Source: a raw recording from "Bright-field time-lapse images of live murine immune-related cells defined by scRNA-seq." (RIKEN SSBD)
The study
The depositors filmed single live mouse cells without labels, isolated each with an automated cell picker, and used single-cell RNA sequencing to give each its type. One set covers three cell lines (T cell, leukemia, hematopoietic progenitor); another covers primary blood CD4+ T, CD8+ T and B cells.

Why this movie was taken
It is one of many recordings collected to pair a cell's appearance over time with its sequenced type. This cell was assigned to the T cell line; the three lines were apparently imaged as a mixture (inferred from the file name). Greyscale bright field, Nikon Ti2-E, 20x objective, one focal plane; brightness is optical contrast that depends on focus, not a reporter. There are 30 frames, 1 min apart, 0 to 29 min. The field is a 32 x 32 µm crop, enlarged 4x from 100 x 100 pixels (0.08 µm per pixel as shown), so fine detail is interpolated. Contrast is fixed; no frames were dropped or averaged. The crop appears re-centred on the cell in each frame, so travel cannot be read. No treatment, stimulus or control is recorded; medium, temperature and substrate are unknown.

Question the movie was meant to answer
What do the outline, size and internal bright-field texture of this cell look like over 29 minutes, and do they change?

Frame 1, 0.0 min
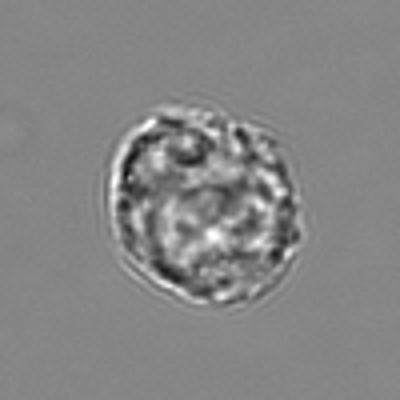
The subject is a single mouse cell assigned by its transcriptome to a T cell line. Such lines are proliferating lymphoid cells, usually grown in suspension, with a large nucleus inside a thin layer of cytoplasm holding mitochondria, vesicles and ribosomes. Beneath the membrane, an actomyosin cortex keeps the cell round, and local actin assembly or cortical weakening can push out ruffles, microvilli or blebs. With no label or recorded stimulus, the movie probes the cell's unprompted behaviour: whether outline, size and internal texture hold steady over half an hour.

The cell is now rounded and about 15 µm across, roughly twice the diameter known for resting primary T cells and in keeping with a growing, cycling line. Its sharp, continuous edge suggests an intact membrane, though without a viability dye that is an inference. The surface is uneven: one flank is smooth, while the opposite flank is finely scalloped, probably by small folds or protrusions. No uropod or leading lamella marks it as polarised for migration. A large rounded domain bounded by a faint arc is probably the nucleus, lying off-centre. A ring-like body near the margin could be a vacuole or a surface bleb seen from above; one focal plane cannot decide. Neither a cleavage furrow nor a clear metaphase plate is visible.

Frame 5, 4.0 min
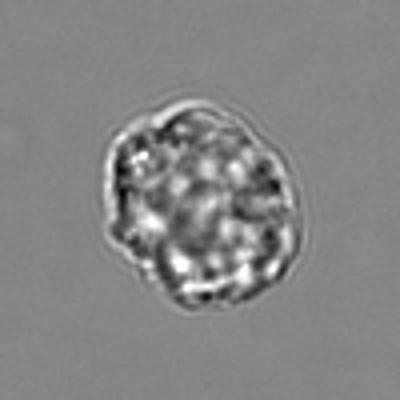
The cell is actively remodelling its surface while keeping its overall size, still about 15-17 µm across. Broad, shallow bulges change position from minute to minute: a thin, granule-poor rim widens along one flank at 2 min, a notch then indents the margin, and by 4 min a smooth cap has swelled on the opposite side. These are probably low blebs, where cytoplasm pushes out membrane over a locally weakened cortex before actomyosin rebuilds beneath it. Broad ruffles or rolling of a loosely attached cell could look similar. No bulge persists as a leading edge, so this is not stable migratory polarity.

The ring-like body is lost as a distinct feature by 1 min, which makes a fixed vacuole less likely, though it may have left focus. The scalloped flank has also smoothed. A rounded central domain remains traceable through 2 min, then becomes unclear; the stronger spots at 4 min could be vesicles or a focus shift, not proof of new granules.

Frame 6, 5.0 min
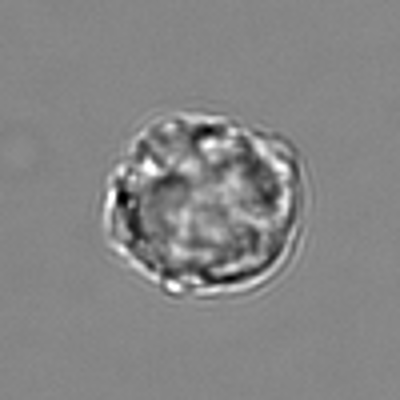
The cell has withdrawn its smooth cap within a minute, and new, smaller bulges have formed elsewhere. A low, clear-edged bulge now sits on the shoulder beside the former cap, a shallow pocket lies along the opposite flank, and a small knob projects from the lower margin. This turnover fits blebbing, with cortical actin and myosin probably pulling one bulge back while membrane lifts where the cortex is weaker. Rolling of a loosely held cell could also move a bulge around the outline, so one-to-one retraction is not proven.

The outline is rounder, about 15.5 by 14.5 µm, against roughly 16 by 17 µm before. Reshaping or a turn could explain this without volume loss. Most of the strong internal spots faded together, too widespread for granules to have been lost, which favours a focus shift or rotation. A broad, smoother central region, probably the nucleus, is easier to trace again, with coarser texture crowded toward the rim.

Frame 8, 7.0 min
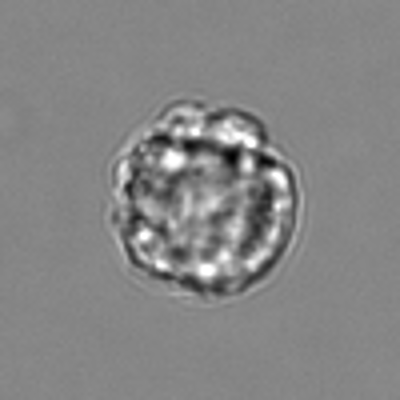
The cell has split a broad cap on one pole into two neighbouring lobes. At 6 min the knob and the shoulder bulge are no longer distinct and the outline is almost round, but a mottled rim 2-3 µm deep already spans this pole above an inner arc. By 7 min two rounded lobes, about 4-5 µm wide and up to 3 µm high, stand there with a cleft between them. Their edges reach only about 0.5 µm farther than the rim did, while the cleft and one shoulder have drawn in by up to about 1 µm. The lobes were therefore shaped largely by local retraction rather than thrust out whole. Membrane already lifted from the cortex, then pulled back in places as actomyosin re-formed, would fit. The dark line across their bases may be cortex left behind, or just an optical edge. Ruffles, or lobes rolled into view, remain possible.

Overall span stays near 15 µm, so the cell probably redistributed volume rather than swelling. The lobes are small and confined to one pole, unlike a cleavage furrow, and the cell has not fragmented as in late apoptosis. The bright peripheral spots have returned, again consistent with focus or rotation.

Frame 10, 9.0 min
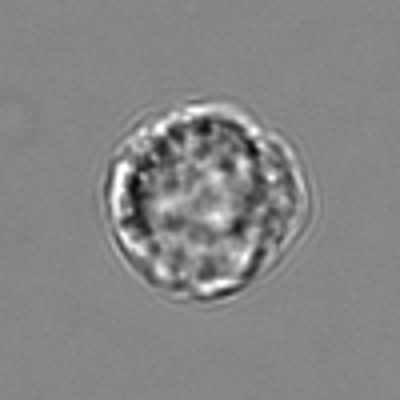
The cell has merged its two lobes into one smooth dome within a minute. By 8 min the cleft and the drawn-in shoulder have filled outward by about 1 µm while the lobe tips roughly hold their reach, and the dark line once 2-3 µm deep at their bases has been replaced by one about 1 µm beneath the edge. Cytoplasm probably filled the lobes as cortex re-formed at their margin, though a turn or focus shift could also exchange the lines. The opposite side is now angular, with a straight edge running between two corners, one ending in a tiny spike. Pressure alone should make rounded blebs, so these corners suggest membrane drawn taut over actin-supported folds or held at small contact points. Ruffling probably contributes alongside blebbing.

By 9 min the corners have relaxed and a broad crescent, about 10 µm long and 3 µm deep, lines one flank. Its mottled interior suggests cytoplasm with small organelles or a folded surface, and the dark arc at its base could be cortex or an optical edge. Rotation could also have brought it into view. The cell still spans about 16 µm, giving no clear sign of swelling, and its internal spots have again changed too broadly to track individual organelles.

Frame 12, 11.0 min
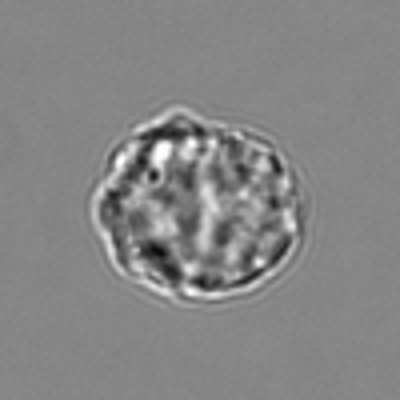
The cell has drawn in its broad crescent and started new protrusions elsewhere, so its cortex is still being remodelled without a lasting front. At 10 min the former crescent flank is smooth, while a knob about 2 µm wide stands at a neighbouring pole. By 11 min a pointed cap, 4-5 µm wide, occupies roughly that pole, and a low bulge has risen on an adjacent flank. The knob may have grown into the cap, but a turning cell could also present a different protrusion. The cap's peaked shape again suggests that actin-supported folds contribute alongside blebs.

The cell body is now slightly oval, about 16.5 by 14 µm without the cap, which reshaping or tilt could explain without volume loss. A narrow pale bar, at least 6 µm long, now crosses its centre. It could be a nuclear fold or, less securely, an edge-on chromosome plate; its absence at 10 min and possible dependence on focus leave mitosis unproven. A ring-bounded domain near the margin at 10 min is no longer distinct, so a stable vacuole is unlikely.

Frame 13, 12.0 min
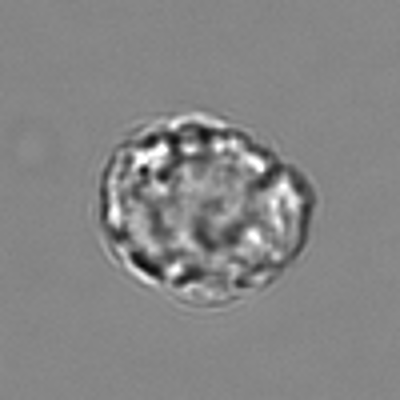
The cell has drawn down its pointed cap and pushed out a new bulge on another flank, the one that carried the crescent at 9 min, so protrusion can return to a site it has left. The cap is now a low swell and the opposite flank's earlier bulge has flattened. The new bulge is about 8 µm wide and 2-3 µm high, with a notch at one shoulder and a blunt corner. Its mottled, streaky interior suggests cytoplasm with organelles or folded membrane, so pressure-driven blebbing and actin-supported ruffling both remain plausible. A shallower, clearer pocket has also formed along the lower margin.

A small dark spot beside a bright patch lies near the cap in both minutes, but the texture around it has changed too much to show that it is the same structure. A turn therefore cannot be excluded. The cell spans about 17 by 15.5 µm including bulges, without clear swelling.

The pale central bar is gone, weakening the chromosome-plate idea. A smoother central region, probably the nucleus, shows again inside a coarse rim.

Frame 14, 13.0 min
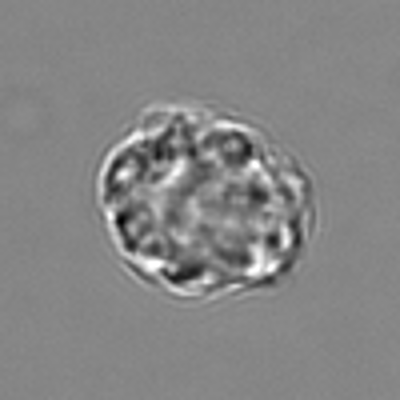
The cell has partly drawn in its flank bulge and lifted a new, low one at a neighbouring pole, continuing its cycle of brief, shifting protrusion. The old bulge is now a shallower, crumpled band, as expected if actin and myosin are reassembling beneath the membrane and pulling it in. The new bulge, about 5 µm wide and under 2 µm high, is clear and granule-poor, which fits an early bleb filled mainly with fluid cytoplasm. The pocket along the lower margin has shrunk and the surface beside it has dipped slightly inward.

Several ring-like bodies, the clearest about 3 µm across, now lie near the margin. They could be vesicles, or blebs and folds seen from above. Much of the rim has also turned from dark to bright, so focus has probably shifted, and the dark spot and bright patch near the old cap are no longer identifiable; a turn remains possible. The cell still spans about 17 by 15 µm, without clear swelling, around a smoother, probably nuclear, centre.

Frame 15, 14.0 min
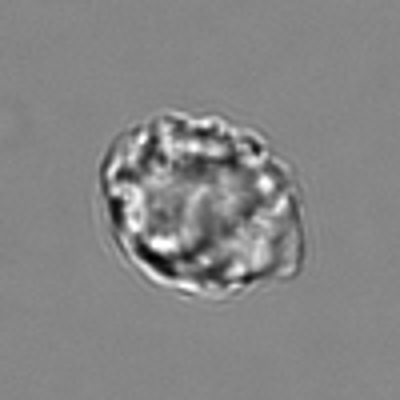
The cell has flattened its clear bulge from the last minute and left a thin, sharp-cornered flap on the flank where the crumpled band lay. The flap is about 6 µm long and 2 µm deep, and its clear interior means that few organelles have entered it. Its edge reaches little beyond the earlier band, by less than about 0.5 µm, while the surface just above it has drawn in by almost 2 µm. The flap may therefore be the part of the old bulge that has yet to retract, creased as the membrane slackened. Its straight edge and corner would also fit a sheet or ruffle held out by actin. The pole that carried the clear bulge is now finely scalloped, probably with small folds of slack membrane left as the cortex pulled in, while the lower margin has smoothed and lost its dip.

The cell is more oval, roughly 18 by 14 µm including the flap, which does not require a gain in volume. The ring-like bodies are no longer distinct, weakening the case for stable vesicles. A faint curved band, about 4 µm long, crosses the smoother centre and is probably a nuclear fold; focus or a turn could still explain some of the changed texture.

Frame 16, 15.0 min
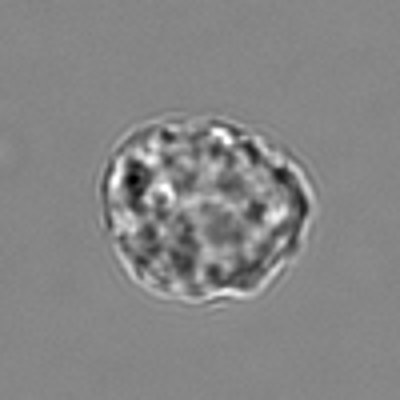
The cell has drawn in its sharp-cornered flap and rounded up, while a blunt corner now marks the neighbouring pole. Where the flap stood, the flank runs almost straight, with a second line just inside it. This could be the flap collapsed against the body, or the cortex beneath a thin remaining fold. The angular shape again points to actin-supported folds as well as blebs. A shallow notch dents the lower margin, and the scalloped pole has smoothed under a low, clear rim, as expected if slack membrane was taken up or pushed outward.

The cell spans about 17 by 15 µm, with no clear swelling. Coarse mottling now covers much of the former smooth centre, so the nucleus is harder to trace; focus has probably moved toward cytoplasm or surface folds above or below it, though a turn would also do this. The curved band is gone, leaving only a faint arc in another orientation, so my nuclear-fold reading is weaker. A ring-like body about 2 µm across could be a vesicle or a bleb seen from above.

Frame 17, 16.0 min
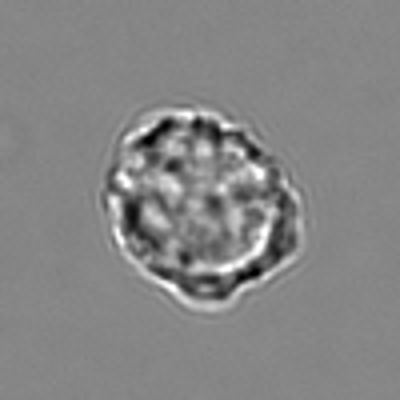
The cell has pushed out a rounded lobe where its lower margin was notched a minute ago, while the blunt corner of the neighbouring pole has drawn in by almost 2 µm. The lobe is about 4-5 µm wide and 2 µm high. Its smooth outline fits a pressure-driven bleb, and in chemotaxing Dictyostelium blebs start preferentially where the surface is concave [PMC5532237]. A clearer rim now lines the adjoining flank, where another blunt corner suggests an actin-supported fold. The upper margin has also bulged by about 1 µm and become angular, with a small indentation beside one shoulder, so remodelling involves several sites at once.

A strong arc, at least 8 µm long, now lies 2-3 µm inside the lobe and flank. It could be cortex left behind as membrane lifted, the cell-body edge beneath overlapping folds, or the nuclear border. Because it continues beyond the lobe, it cannot be just that bleb's base. Focus or a turn may have revealed it, since texture has changed throughout and the ring-like body is no longer distinct. The cell still spans about 16 µm, without clear swelling.

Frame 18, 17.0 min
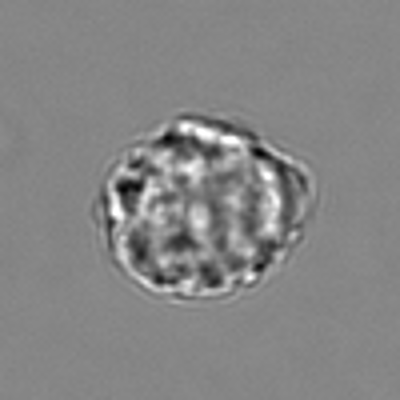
The cell has drawn in its lower lobe within a minute and now carries a clear, low cap higher on the adjoining flank. The cap is about 7 µm wide and 2-3 µm high, and its rounded, granule-poor form fits a bleb filled mainly with fluid cytoplasm. Between it and the smoothed lower margin, the surface is finely beaded, probably with small folds of slack membrane left by retraction. The opposite shoulder runs nearly straight from a blunt corner above a strong band, which suggests an actin-supported fold as well.

The inner arc has disappeared where the lobe was withdrawn, but a shorter, patchier one lies beneath the cap. That favours cortex or the cell-body edge under a protrusion over the nuclear border. A partial turn could also have carried the rim and arc to this position, although it would not by itself explain the lost lobe.

The cell spans about 17 by 14.5 µm, without clear swelling. Coarse mottling still obscures the nucleus.

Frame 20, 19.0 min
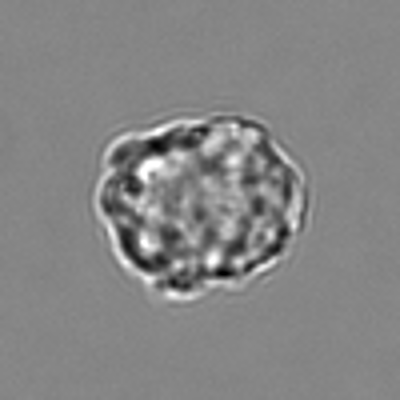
The cell has drawn down its clear cap over two minutes and raised several smaller bulges elsewhere, so it is now protruding at separate sites rather than from one front. At 18 min the cap was already a low, peaked rim, and a new shallow bulge, about 5 µm wide, stood on the neighbouring shoulder above a strong band. By 19 min that bulge has blended into a broad dome. Two rounded lobes, 3-5 µm wide and parted by a notch, have risen on the opposite flank, which was smooth at 18 min, and a third sits on the lower margin. Their rounded outlines fit blebs, with the notch probably marking membrane still held by cortex.

The coarse interior keeps more of its pattern from 17 to 18 min than in most other minutes, without any turn, so the cap probably sank in place. By 19 min the match has largely gone, so a turn cannot be excluded for the new lobes. The cell still spans about 17 by 14.5 µm, without clear swelling. A finer-textured centre, probably the nucleus, is traceable again inside a coarse rim; a focus shift may have revealed it.

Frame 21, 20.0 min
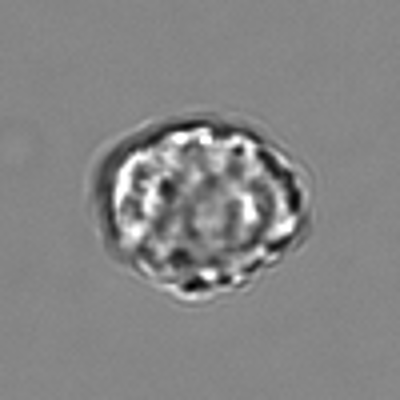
The cell has replaced its two-lobed flank with one smooth curve, so those protrusions again lasted only a minute or two. The notch between the lobes is gone, and a continuous, granule-poor rim, just under 2 µm deep, now runs along this flank and over the adjoining shoulder. The lobes may have merged into a broad, shallow bleb as membrane came off the cortex between them, with the strong inner band marking cortex or the cell-body edge. They may instead have retracted, because the rim's contrast has reversed and a focus shift could widen it. The lower lobe persists as a low swell, and the margin beside it has become finely beaded, probably with small membrane folds.

The interior cannot be matched to the previous minute, so a turn remains possible. A curved line now partly encloses a smoother, off-centre domain, perhaps the nucleus. The cell still spans about 17 by 14.5 µm, without clear swelling.

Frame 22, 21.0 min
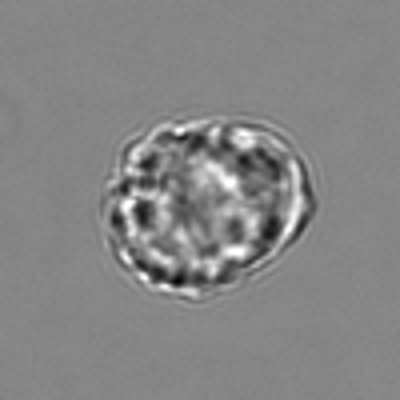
The cell has lost the clear rim along one flank and defined a low, peaked cap at the opposite pole, the side that carried a cap at 17 min. Where the rim lay, the margin has drawn in by no more than about 0.5 µm and is now crumpled and finely scalloped, with coarse texture reaching almost to the edge. That fits a shallow bleb drawn in by reassembling actomyosin, leaving small folds of slack membrane, although a focus shift may have exaggerated the rim a minute ago.

The new cap is about 7 µm wide but only 1-1.5 µm deep, with a smooth, continuous arc beneath it, probably cortex or the cell-body edge. The tip has scarcely advanced. The lower flank beside it has drawn in by about 1 µm, so retraction has shaped the cap at least as much as outward push. Its clear interior suits a bleb, while its point suggests membrane tented by actin or held at a small contact. The beaded margin beside it has smoothed.

The cell still spans about 17 by 14.5 µm, without clear swelling. The smoother domain enclosed by a curved line is no longer distinct, so calling it nucleus remains insecure; focus or a turn could explain this.

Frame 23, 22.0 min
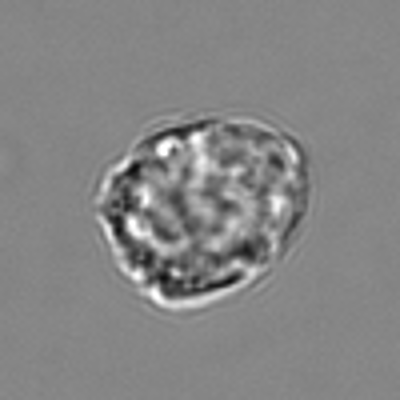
The cell has drawn down its peaked cap and is now rounding outward at the shoulder above it, its largest bulge at this time, while lesser folds form along the lower margin and at the opposite pole. Only a thin, low rim remains where the cap stood, as expected if actomyosin is pulling the membrane back. The neighbouring upper shoulder has moved outward by roughly 0.5-1 µm as a smooth, broad dome, so cytoplasm probably shifted a short way round rather than to the far side. The lower margin now carries a shallow shelf about 8-9 µm wide and under 2 µm deep, with a sharp shoulder at one end and a dark, streaked interior. Its long, nearly straight edge suggests an actin-supported fold, though a broad bleb would also fit.

The crumpled, scalloped flank has become two fairly straight edges meeting at a small point. Slack membrane there was probably drawn taut over an actin-supported fold or a small contact.

Internal texture is finer and rearranged throughout, so focus or a turn may contribute, and the nucleus cannot be outlined. The cell still spans about 17 by 15 µm, without clear swelling.

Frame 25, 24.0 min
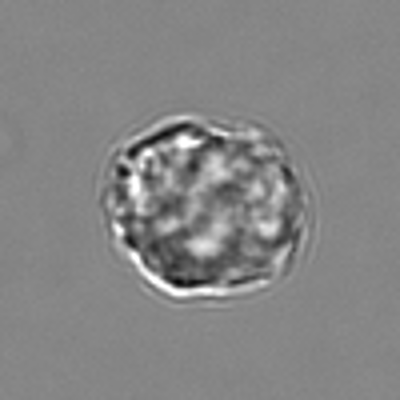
The cell has turned its pointed flank into a rounded lobe, withdrawn it within the next minute, and drawn a new peak from its upper margin. At 23 min the lobe was about 6 µm long and under 2 µm deep, with a notch at one end, as expected if membrane lifted from the cortex up to a point where it still held. By 24 min that flank is mostly drawn in, fitting bleb retraction by actomyosin, and the broad dome on the far upper shoulder has also sunk by about 1 µm. The new peak's nearly straight edges, beside a finely scalloped shoulder, suggest an actin-supported fold, and the lower shelf has shrunk to a thin rim with a blunt corner.

A bright patch under the upper margin can be followed from 22 to 24 min, shifting by about 1 µm in the last minute. This mildly favours local remodelling over a large turn, although the rest of the texture cannot be matched. A curved band around a smoother central patch appeared only at 23 min, so it is not secure evidence of nuclear structure. The cell spans about 16 by 14.5 µm, and its slightly smaller outline could reflect retraction alone.

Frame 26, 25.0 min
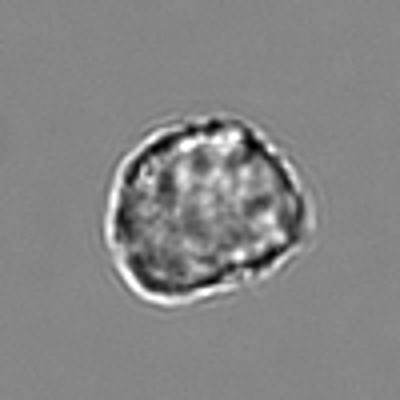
The cell has drawn in its upper peak and the lower margin's blunt corner while rounding out the adjoining lower flank, so it is now a blunt wedge. That flank, indented a minute ago, has moved outward by about 1.5-2 µm as a smooth curve, and the narrow pole of the wedge has advanced by nearly 1 µm. Cytoplasm probably flowed there as cortical tension rose elsewhere, but a dark band still follows the edge closely, so no cleared, detached bleb is evident.

On the other side of the lower margin, the surface has pulled in by about 1 µm and is finely puckered, probably slack membrane left by retraction. The scalloped upper shoulder has straightened and meets this margin at a blunt corner, where actin folds may hold the membrane taut. One frame of wedge shape is not migratory polarity.

The bright patch beneath the upper margin can no longer be matched securely, so a turn could contribute to the new shape. The finer central texture may reflect focus, and the nucleus cannot be outlined. The cell spans about 16.5 by 15 µm, without clear swelling.

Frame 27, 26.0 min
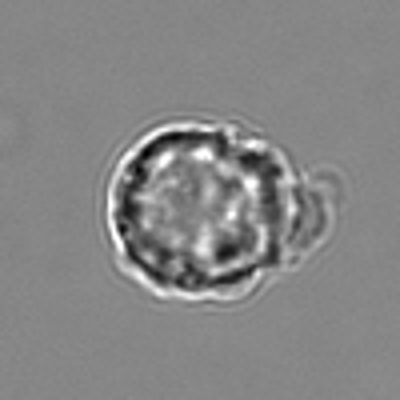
The cell has rounded its wedge-shaped body and pushed a compound protrusion from the pole where the wedge had narrowed, its farthest-reaching so far. This is the same side that carried the crescent at 9 min, the bulge at 12 min and the caps at 17 and 21 min, so protrusion keeps returning to it. The main cap is about 6-7 µm wide and 3 µm deep, with a fainter lobe at one shoulder. Its pale, granule-poor interior suits a bleb filled mainly with fluid cytoplasm. The curved lines inside it could be successive bleb edges, cortex re-forming, or a folded, actin-supported sheet, and its low contrast suggests it is thin or lies off focus.

The lower flank that bulged a minute ago has drawn in, so cortical tension there may have driven cytoplasm toward the new cap. A notch divides the upper margin from a separate shoulder bulge, and a small clear pocket has lifted below. The body is now about 15 by 14 µm without the cap, which fits redistribution rather than swelling. A finer-textured centre, perhaps the nucleus, shows again inside a coarse rim, though focus or a turn may contribute. One frame cannot make this a lasting front.

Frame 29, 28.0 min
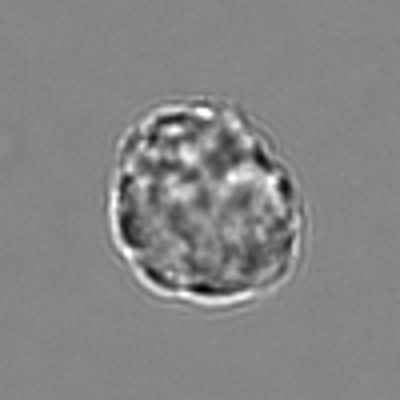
The cell has withdrawn its far-reaching cap over two minutes and spread its body toward the upper margin, so even this protrusion did not become a front. At 27 min the cap had narrowed to a knob about 4 µm wide, sharper than before and crossed by curved lines near its base. That fits a bleb reclaimed as actomyosin re-formed beneath its membrane, though a folded sheet could gather in the same way. The notch and shoulder bulge beside it had already smoothed.

By 28 min the knob is gone, and an oblique, slightly dented flank runs up to a broad dome. The dome is coarsely mottled close to its edge, suggesting that organelle-bearing cytoplasm filled it, unlike the clear cap. The dent is one-sided, so it is not evidence of a cleavage furrow.

A bright arc borders finer texture in the lower half, perhaps the nucleus. Texture changed everywhere, so a turn or focus shift may contribute. The cell spans about 16.5 by 15.5 µm; its larger body outline could reflect flattening or cap reabsorption without swelling.

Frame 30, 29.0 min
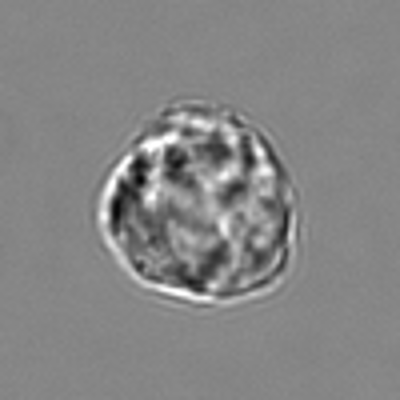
The cell has drawn in the shoulder of its upper dome by more than 1 µm, leaving a low cap there, and has rounded out the neighbouring flank slightly, by about 0.5 µm. Cortical tension at the shoulder probably pushed cytoplasm sideways, and the dark, mottled texture close behind the bulging flank suggests that organelles moved with it. The cap, about 6 µm wide and 1-1.5 µm deep, could be membrane lifted from the cortex or the remains of the retracting dome. The dent on the opposite flank has filled out by up to 1 µm, further evidence against a furrow there. A thin double edge at the lower corner may be a shallow bleb or fold.

The bright arc is gone, weakening my nuclear reading; focus or a turn may explain the rearranged texture.

The cell spans about 16.5 by 15.5 µm. Over 29 minutes its surface has remodelled repeatedly, probably by blebbing and ruffling, and most often toward one side, without clear swelling, division or a sustained front. One of three other cells of this line filmed in the same series reshapes in a similar way, while two stay nearly smooth, so the behaviour is neither unique to this cell nor shared by all. With no treatment or viability control, its cause remains open.

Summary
This cell of a T cell line continually reshapes its surface around a body of steady size. Its actomyosin cortex probably sets up the cycle: where the cortex weakens or releases the membrane, pressure lifts a bleb, and actin and myosin then rebuild beneath it and pull it in. Straight-edged, sharp-cornered flaps suggest that actin-supported ruffles may contribute too, although some corners were left by retraction around them.

The cell began rounded, with one scalloped flank (0 min). A cap on one pole split into two lobes at 7 min, which merged into a dome by 8 min. A broad crescent followed at 9 min, a pointed cap at 11 min, a flank bulge at 12 min that collapsed to a sharp flap by 14 min, and a lower lobe with a strong inner arc at 16 min. A shelf and a shoulder dome formed at 22 min, and the farthest-reaching cap at 26 min, which shrank to a knob at 27 min and was gone by 28 min. Most protrusions lasted one to two minutes. They returned most often to one side of the cell, but none became a sustained front. At 29 min the cell was rounded again, with a low cap, and had not divided or fragmented.

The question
The movie answers this partly. The outline clearly changes: compare the nearly round cell at 0 min with the pointed cap at 11 min, the lobe and blunt flank at 16 min, the shelf at 22 min, the cap at 26 min and the low cap at 29 min. Projected size is steady: the outlined area varies by only about 3% around its mean with no clear trend, while spans range from 14 to 18 µm as protrusions come and go. One plane cannot show volume. Internal texture stays mottled but is largely replaced between successive frames. A turn in the image plane does not restore the match, so focus shifts, rolling out of the plane or rapid internal movement remain as explanations. The nucleus is never securely outlined.

Three other cells of the line give some context. One reshapes almost as actively; two are smaller and nearly smooth, and keep their internal pattern from minute to minute. They were filmed at a visibly different focus, so part of the contrast may be optical. Lively reshaping is thus not a constant feature of this type. No control shows whether it reflects cell state, attachment or stress.

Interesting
1. Protrusion turned over within a minute or two, yet the farthest point of the outline lay on the same side of the cell in about two thirds of frames, against a quarter expected by chance. The three other cells showed no such strong bias. The cortex may be weaker there, or the cell attached unevenly; moderate confidence in the bias, because successive frames are not independent and the cell may turn, and low confidence in its cause. Film with membrane, F-actin and myosin II markers on adhesive and non-adhesive surfaces, with a viability dye.

2. Some protrusions were clear (17, 26 min), while others were mottled or sharp-cornered (9, 14 min). Blebs and ruffles may coexist; moderate confidence. Blebs commonly grow for 10-30 s and retract over 1-2 min [PMC4632591], and in mouse cytotoxic T cells with reduced Arp3 they took about 19 s and 32 s [PMC7028084]. Frames a minute apart can therefore skip whole blebs, so 1-2 s intervals are needed. Arp2/3 inhibition alone would mislead, because partial loss of Arp3 itself makes these T cells bleb [PMC7028084]. Timing is the better test: bleb membrane should advance before F-actin arrives, whereas a ruffle should carry F-actin from the start.

3. The interior changed almost completely each minute here, but partly persisted in the two smooth cells. Surface remodelling may stir or roll the contents, or focus may drift more in this field; low confidence. Only the minutes 9-10 and 17-18 kept clearly more of the pattern than chance, and one bright patch could be followed from 22 to 24 min. Focus stacks with nuclear and lysosome dyes would separate rolling from organelle movement.

